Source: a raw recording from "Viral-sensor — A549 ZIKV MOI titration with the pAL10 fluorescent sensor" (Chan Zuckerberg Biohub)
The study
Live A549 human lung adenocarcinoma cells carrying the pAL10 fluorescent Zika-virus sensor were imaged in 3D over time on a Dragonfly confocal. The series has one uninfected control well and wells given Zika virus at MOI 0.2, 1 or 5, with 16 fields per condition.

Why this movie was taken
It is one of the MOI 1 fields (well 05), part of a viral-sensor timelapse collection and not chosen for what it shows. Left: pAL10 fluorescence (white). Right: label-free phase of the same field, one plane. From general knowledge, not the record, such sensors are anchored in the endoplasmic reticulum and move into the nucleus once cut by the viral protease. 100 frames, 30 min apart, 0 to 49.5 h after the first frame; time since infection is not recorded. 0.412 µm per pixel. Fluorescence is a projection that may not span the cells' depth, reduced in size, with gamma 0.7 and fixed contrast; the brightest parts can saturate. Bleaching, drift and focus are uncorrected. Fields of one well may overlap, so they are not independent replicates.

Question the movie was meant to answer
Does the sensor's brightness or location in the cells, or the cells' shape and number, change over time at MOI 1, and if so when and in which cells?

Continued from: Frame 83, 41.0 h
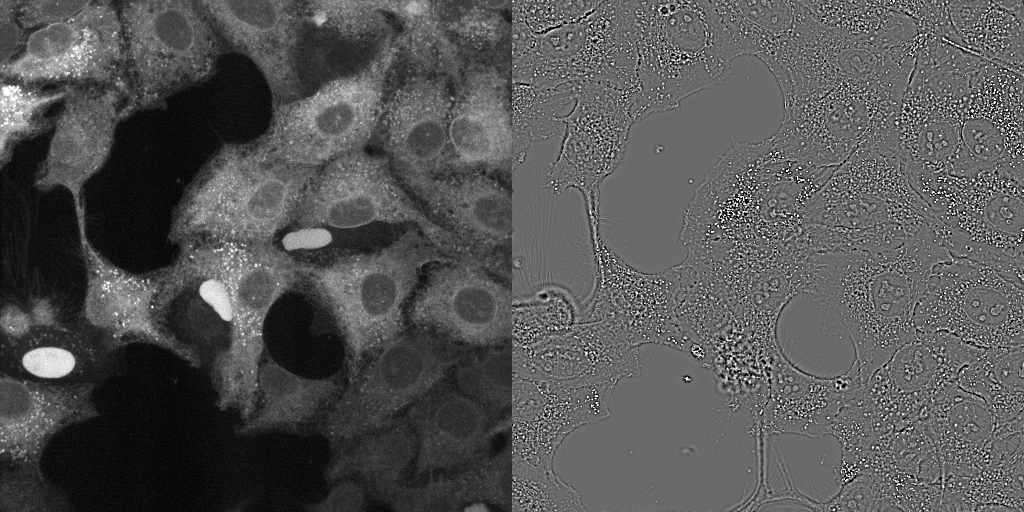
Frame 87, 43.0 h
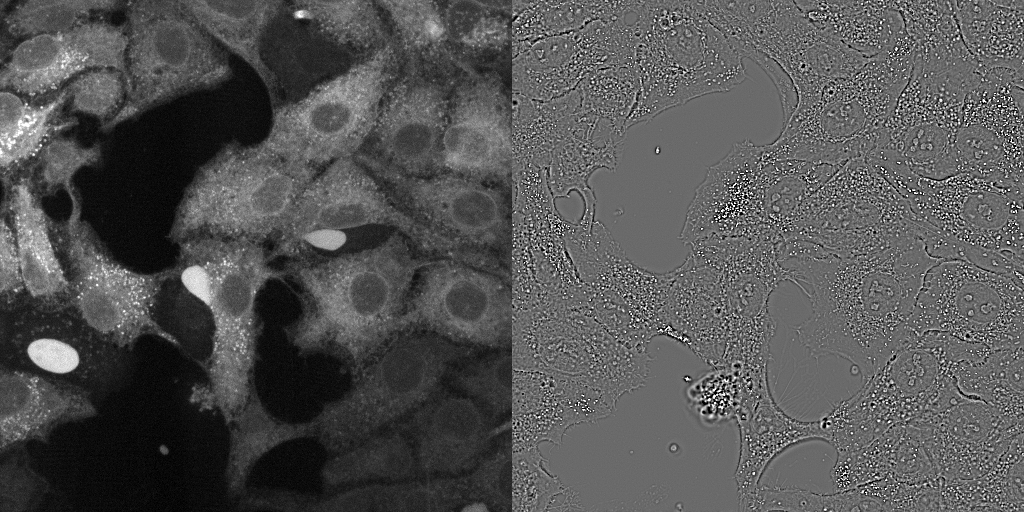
The bright uncleaved cell beside the fourth converted cell appears to have divided, which resolves why it rounded at 41 h. Its two small lobes become separate bodies, and by 42 h two cells spread side by side on the old footprint. By 42.5-43 h the better-resolved daughter is elongated, with a nucleus darker than its cytoplasm, so proliferation continues beside active protease.

The punctate cell's tether thins at 41.5 h and is lost by 42 h, leaving a folded stump as its upper partner withdraws. A new bridge forms by 42.5 h and thickens, showing that contacts can break under tension and quickly reform. The gap beside the cell between the edge cell's daughters enlarges as its neighbour retracts, leaving fibres.

The lone cell's remnant compacts into a granular cluster with little pAL10, consistent with lost membrane integrity. Both daughters and the fourth converted cell keep bright nuclei. The upper daughter's nucleus tapers at one end by 43 h, probably under mechanical strain; neither daughter shows the lone cell's nuclear leakage.

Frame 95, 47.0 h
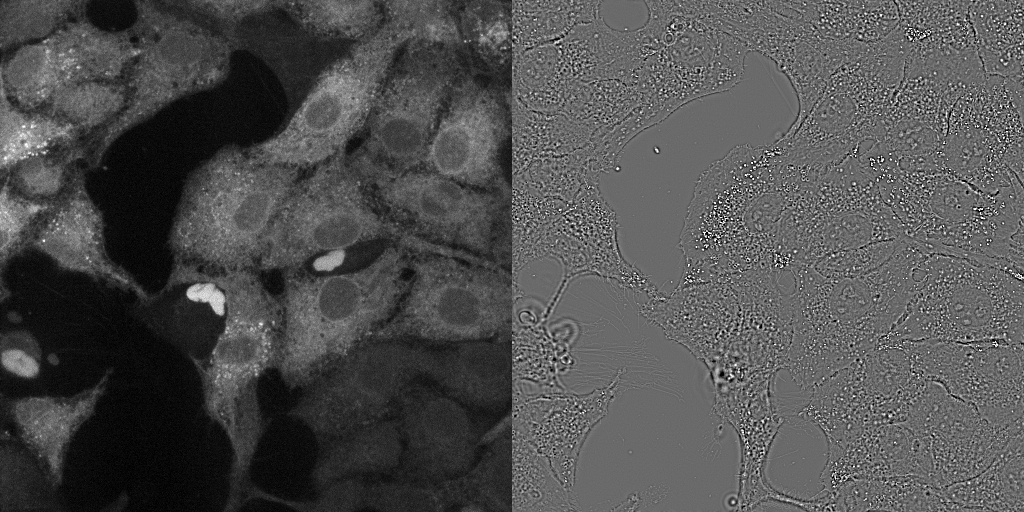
The converted cell at the field edge, probably the fourth, now collapses, 13 h after its nucleus came back into view and about 21 h after the fourth cell's cleavage was first seen if they are the same. Its nucleus is a smooth, filled oval through 46.5 h, although gaps have already opened along a neighbour, suggesting weakened adhesion or tension. By 47 h the cell has shrunk into a blebbing body with retraction fibres. Its nucleus is smaller and dimmer while the surrounding cytoplasm is brighter, so fragment is probably leaking out. A persisting compact nucleus argues against mitosis. This repeats the lone cell's sequence, fitting apoptosis-like death late in infection, though the pathway is unproven.

Both of the edge cell's daughters stay attached, but their nuclei become progressively lobed, the upper from about 45.5 h. The growing perinuclear compartment, crowding or early chromatin condensation could cause this.

The uncleaved cell between them carries the lone cell's shrinking remnant over its body, perhaps engulfing it, and still has a dark nucleus. Neighbours largely close the gap beside it, and no new conversion appears.

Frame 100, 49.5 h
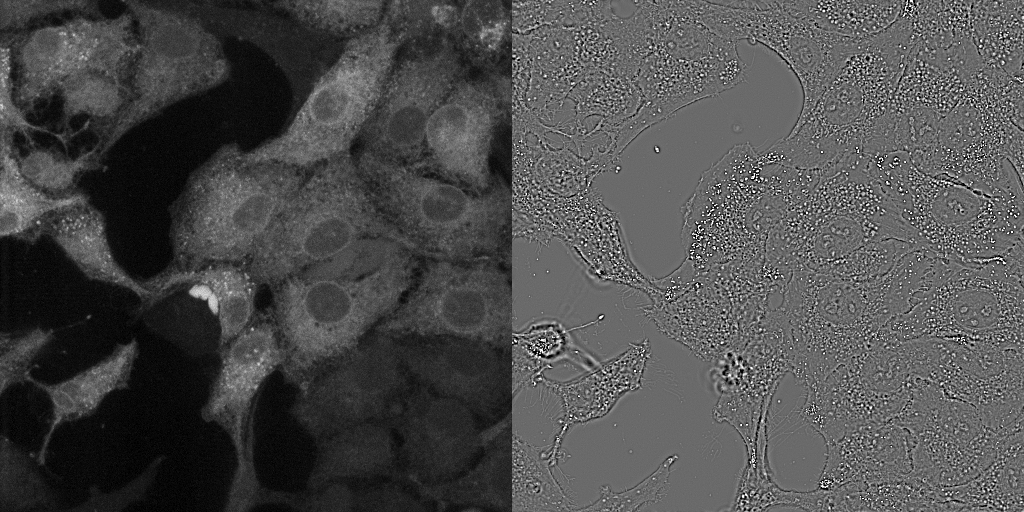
Cells that had cut pAL10 now lose their nuclear store in two different ways, while uncleaved neighbours keep dividing. The collapsing cell's fluorescence disappears by 47.5 h, leaving a compact, blebbed remnant, as expected if its plasma membrane ruptured.

The edge cell's upper daughter instead redistributes its fragment in the same half hour: nuclear signal falls by about half while cytoplasmic signal rises nearly threefold. The nucleus remains faintly brighter than the cytoplasm, and the cell stays flat and labelled through 49.5 h. The fragment has probably leaked through a ruptured or leaky nuclear envelope while the plasma membrane still held it. Without rounding or daughters, and with the nuclear outline still visible, mitosis is unlikely, but death is not proven. The lower daughter persists, its nucleus deeply cleft around the enlarged smooth cytoplasm.

The uncleaved cell beside it divides despite hours of contact: it contracts around an irregular dark core at 47.5 h, separates into two bodies by 48 h, and by 49-49.5 h two spread daughters have dark, rimmed nuclei. The lone cell's remnant stays with the lower one.

Over the movie, then, cleavage remained restricted to a few cells and their descendants, with no visible spread to contacting neighbours.

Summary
The pAL10 sensor is probably held on the ER until Zika NS2B-NS3 cuts it, after which a fluorescent fragment collects in the nucleus. At 0 h every clearly visible cell had reticular sensor and no filled nucleus. The lone cell converted at about 11.5-13 h; the island's edge cell began at about 12 h but its nucleus exceeded the cytoplasm only after 14.5 h. Two more converted cells came into view at about 20.5 h and 26 h, already cut. Converted cells kept crawling, and the edge cell divided at 34.5-36.5 h, its daughters regaining bright nuclei. The lone cell collapsed at 40-41 h and a converted cell at the field edge, probably the fourth, at 47-47.5 h, both losing fluorescence. One edge-cell daughter spilled nuclear signal into her cytoplasm at 47.5 h but stayed flat; her sister's nucleus was deeply lobed at 49.5 h. The third converted cell slid out across the lower edge of the field at about 35 h, nucleus still bright. Around them, uncleaved cells migrated, divided and partly closed the sheet, keeping mostly dark, rimmed nuclei.

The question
The movie answers partly. Sensor location clearly changes in at least four cells, with onset timed in two; frames at 23.5, 31.5 and 38.5 h show filled nuclei over depleted cytoplasm, against dark nuclei at 0 h. Two uninfected fields, sampled across the same 49.5 h, show no such nuclei, while two other MOI 1 fields do, one with many more, so the converted fraction varies between fields. Lasting changes in cell shape come late: collapse at 40-41 and 47-47.5 h; nuclear lobing is marked by 47 h. Cells cover about 18% of the field at 0 h and 75% by 36.5 h, through division, spreading and migration. Median cell brightness falls about 30% over the movie; it falls 20 and 39% in the two uninfected fields, so this dimming needs no viral cause. Without infection staining or infection time, this field cannot prove that Zika caused the individual deaths, nor give an infected fraction.

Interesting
1. The edge cell divided about 22 h after cleavage, so infected cells may pass protease, or only old fragment, to daughters. In another MOI 1 field a filled-nucleus cell also lost its nuclear signal at 46 h and was two bright-nucleus cells by 47.5 h. Division is fairly certain; continued protease activity in the daughters is not. Test: a protease inhibitor or photobleaching of nuclear fragment after division, with viral RNA staining.

2. A smooth cytoplasmic mass, at first as bright as the nucleus and later dim, sat against the indented nucleus of the edge cell, and a similar dim one against that of her lower daughter; the parent's notch came and went. It may be a replication compartment pressing on the nucleus, since Zika replication vesicles gather on one side of the nucleus in A549 cells, inside a vimentin cage [PMC13288479]; crowding is an alternative. The association is moderately sure, its identity a guess. Test: staining for dsRNA, NS3, vimentin and lamin, or correlative electron microscopy.

3. No contacting neighbour visibly converted, even after hours beside a converted cell. Infected A549 cells secrete type I interferon [PMC7349056], which cuts Zika replication in these cells more than 100-fold [PMC7290589], so neighbours may be protected; they may also receive little virus, or need longer. The observation is fairly sure here, the cause unknown. Test: JAK inhibition, neutralizing antibody, longer imaging, and viral RNA staining of neighbours.

